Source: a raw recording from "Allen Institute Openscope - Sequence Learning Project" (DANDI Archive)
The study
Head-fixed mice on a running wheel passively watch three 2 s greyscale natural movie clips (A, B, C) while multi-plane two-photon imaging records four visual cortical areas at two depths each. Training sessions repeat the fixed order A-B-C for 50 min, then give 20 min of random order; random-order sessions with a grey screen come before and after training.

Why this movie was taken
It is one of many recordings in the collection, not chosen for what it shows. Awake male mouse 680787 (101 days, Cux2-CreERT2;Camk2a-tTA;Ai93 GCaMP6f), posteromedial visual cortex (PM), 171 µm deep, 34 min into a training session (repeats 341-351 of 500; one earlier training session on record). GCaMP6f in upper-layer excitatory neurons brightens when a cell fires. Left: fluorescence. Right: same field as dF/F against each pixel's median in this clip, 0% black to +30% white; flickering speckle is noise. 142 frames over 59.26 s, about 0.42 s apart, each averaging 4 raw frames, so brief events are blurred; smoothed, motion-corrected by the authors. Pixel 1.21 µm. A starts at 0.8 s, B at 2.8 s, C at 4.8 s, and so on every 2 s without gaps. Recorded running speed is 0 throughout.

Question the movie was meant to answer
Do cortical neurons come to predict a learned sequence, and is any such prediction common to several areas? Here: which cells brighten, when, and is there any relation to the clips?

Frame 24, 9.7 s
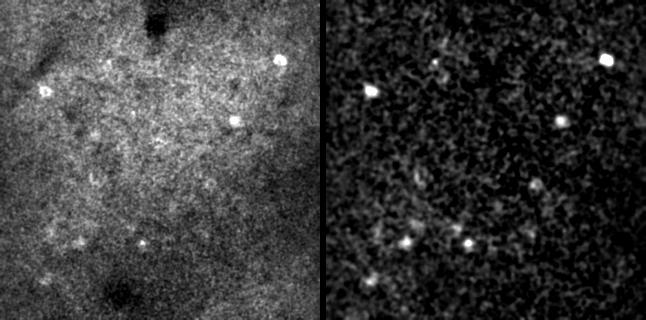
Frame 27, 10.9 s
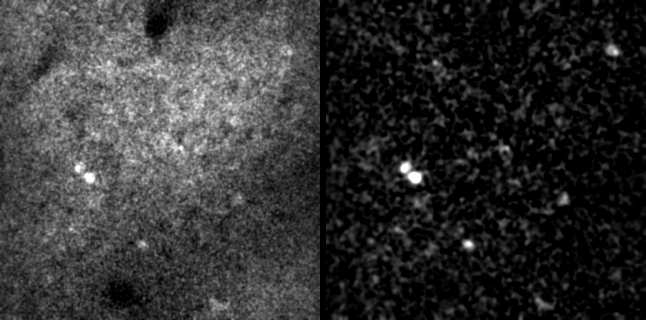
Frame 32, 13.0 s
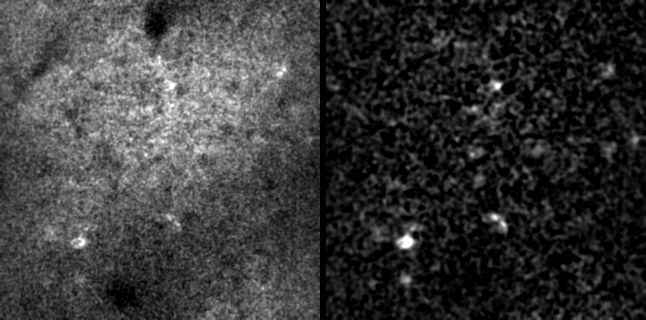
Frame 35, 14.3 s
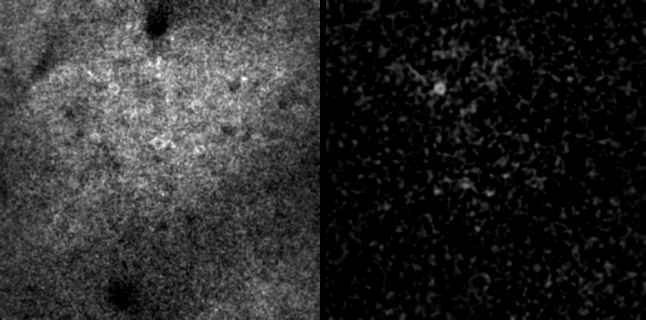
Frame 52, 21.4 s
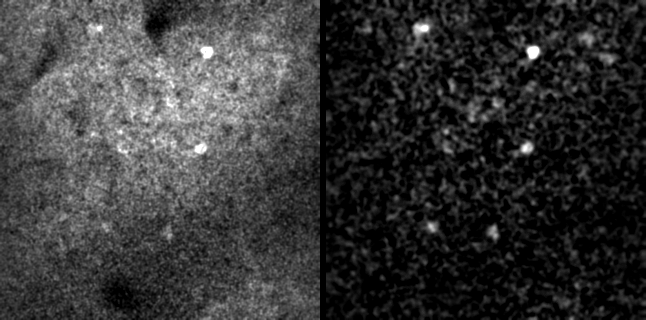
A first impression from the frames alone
Two multi-cell ensembles return together in order seven repeats later: late-A group, then mid-B group. The notes treat the clusters as changing sets in which single cells recur. By position, at least three sites active at 8.4 s (1.6 s into A) are active again at 50.4 s (same phase): the known late-A cell, a soma about 50 µm from it that was the brightest cell at 8.4 s, and one nearer the top vessel. The second of these is also the lone ring-shaped soma at 14.3 s. About 1.7 s later in both repeats, at least four lower-left sites light at 9.7-10.1 s and at 52.1 s (0.9-1.3 s into B). The other late-A frames shown (14.3, 26.5, 38.7 s) contain only one of the late-A cells. Inference: each clip may have a fixed ensemble, and a slow hidden state may decide whether a repeat expresses the whole ensemble or a fragment. The variable gain would then be shared between cells. Chance co-activity of two clip-locked groups is the simpler alternative.

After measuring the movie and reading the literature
Two co-firing cell groups, no proven chain
In one minute of film from a resting mouse, one brain cell marked the same late moment of clip A in 7 of 10 repeats and a separate set of ten cells fired together in 2 of 10, but nothing measured shows that the first group's firing predicts the second's.

Two tests that the reader's chain needs could not be run: all 500 repeats, and pupil or other areas. The one that could, on ten repeats, found no coupling between the groups. A scan-corrected test of the mid-B overlap also came out not significant.

Seen: in repeats 2 and 9 cells near the top vessel light 1.6 s into A, and about 1.3-1.7 s later a second set lights early in B. All 11 sites tested return within about 2 µm, with no motion, splice or focus change. Late A has four sites in common, A2 weak and A4 marginal. Mid B has ten sites above z 4 in both repeats, half outside the lower left.

The groups look different in kind. Late A follows the clip: its main cell fires in 7 of 10 repeats, and the rest of the pattern returns at the same phase without that cell or the source repeats. Over the whole site set, repeats 2 and 9 are not special in late A. This fits sparse, stochastic movie episodes known in V1 (PMC8397750).

The ten mid-B cells also tend, weakly, to fire together at other times. Correlation outside the two events is about 0.1, against about 0 for random groups; it survives removing clip-B phases, regressing neuropil and using only distant pairs. Either half of the set alone is marginal. Preference for clip B is undecided: template tests range from p 0.025 to 0.73 with statistic and repeats excluded. What recruits the cells was not tested.

Processing: each frame averages four raw frames, so order within 0.4 s is lost, and smoothing merges close neighbours. Neither can create the same compact spots 42 s apart. The one-minute excerpt could create the apparent chain: ten repeats, with a pair chosen because both groups fired. Positive residual correlation over all sites is equally large at places without cells, so it is not shared gain.

In 2 of 2 other PM clips of this mouse the mid-B cells do not co-fire and A1 is silent, although other cells there follow the clips. State, day and drift cannot be separated, and registration in one clip is imperfect.

Conclusion: the sightings hold in part and within-group co-firing of ten cells in one movie is modestly supported; ordered expression under one slow state is not. Single-session ensembles are known (PMC8376248). No source paper was found.

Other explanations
1. One hidden state sets expression of both ensembles (reader). For: both are full in the same 2 of 10 repeats; claimed-group amplitudes r 0.75, but on cells picked for firing in both. Against: Mantel r 0.11, p 0.24; leave-one-out amplitudes r -0.14, p 0.65. With 10 repeats these nulls are weak evidence. 0.10.

2. Independent clip-driven cells meeting by chance in both groups. For: exact 6 s periodicity; scan-corrected overlap not significant. Against: off-phase co-firing of the mid-B cells. 0.15.

3. Mid-B is a B-driven ensemble with shared gain. For: template p 0.051 and 0.025; with the ten-cell set, 3 of 3 events with four or more cells fall within 0.54 s of phase (chance 0.024, a check, but two of the three were picked for matching phase and the cells chosen from them). Mid-B residual r 0.096 in 27 responsive sites (p 0.0004). Against: an eight-cell version of the set counts four cells at 43.3 s, phase 0.5 s, and only two at 57.6 s; the set is nearly silent in repeats 4-8. 0.20.

4. Haze, processing or focus artefact. Focus and motion are excluded; neuropil could inflate small sites, though far pairs survive regression. 0.05.

Global gain: residual r over all sites (0.014-0.064) equals that of non-cell places (0.016-0.056), so it is not evidence. Late-A residual r in 18 responsive sites is 0.099 (p 0.004), but 0.014-0.04 (p 0.2-0.35) in other windows.

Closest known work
Nearest for late A: PMC8397750 (opened). V1 cells answer repeated natural movies in sparse, well-timed, stochastic episodes with varying gain. Same: locked, unreliable firing. Differs: V1, weeks.

Nearest for mid B: PMC8376248 (opened). Co-active layer 2/3 ensembles in spontaneous and evoked activity, some seen in a single session. Same kind; differs in stimulus (mainly gratings and a static screen; a natural-movie dataset in its supplements) and does not test clip order.

PMC4534383 (opened): shared multiplicative and additive variability in V1, electrophysiology; nearest to the reader's shared gain. PMC10849505 (opened): V1 sequence learning; search words for ensembles and variability found no match. PMC11015011 and PMC12685297: abstracts only.

Left as new: only that both kinds of group appear in one PM field during a fixed clip sequence, in one mouse and one minute.

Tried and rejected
Late-A to mid-B coupling: null. Global gain: non-cell control equals cells. Scan of overlap with a totals-preserving null: not significant; in the 2.5-3.7 s window repeats 2 and 10 share 8, more than 2 and 9 (5), equal to the shuffle maximum. Maximum-statistic phase test of mid-B templates: null. Residual correlation by phase: main shows excess at early A (0.32, 6 cells), 2.5 s (0.11, p 0.047) and 3.4 s (0.22, 19 cells); other3 (running mouse, V1) shows 0.04-0.09 at 2.5-5 s; other2 and other6 none. Other PM clips: A4 group weakly correlated in other4 (0.064, p 0.03) with one cell event; several sites there match poorly (patch r 0.41-0.62 at four), so absence in other4 is weaker than in other6 (0.89-0.99). The assay works in both: 6 s locking 0.229 in other6, same-clip similarity 0.07-0.08 in other4.

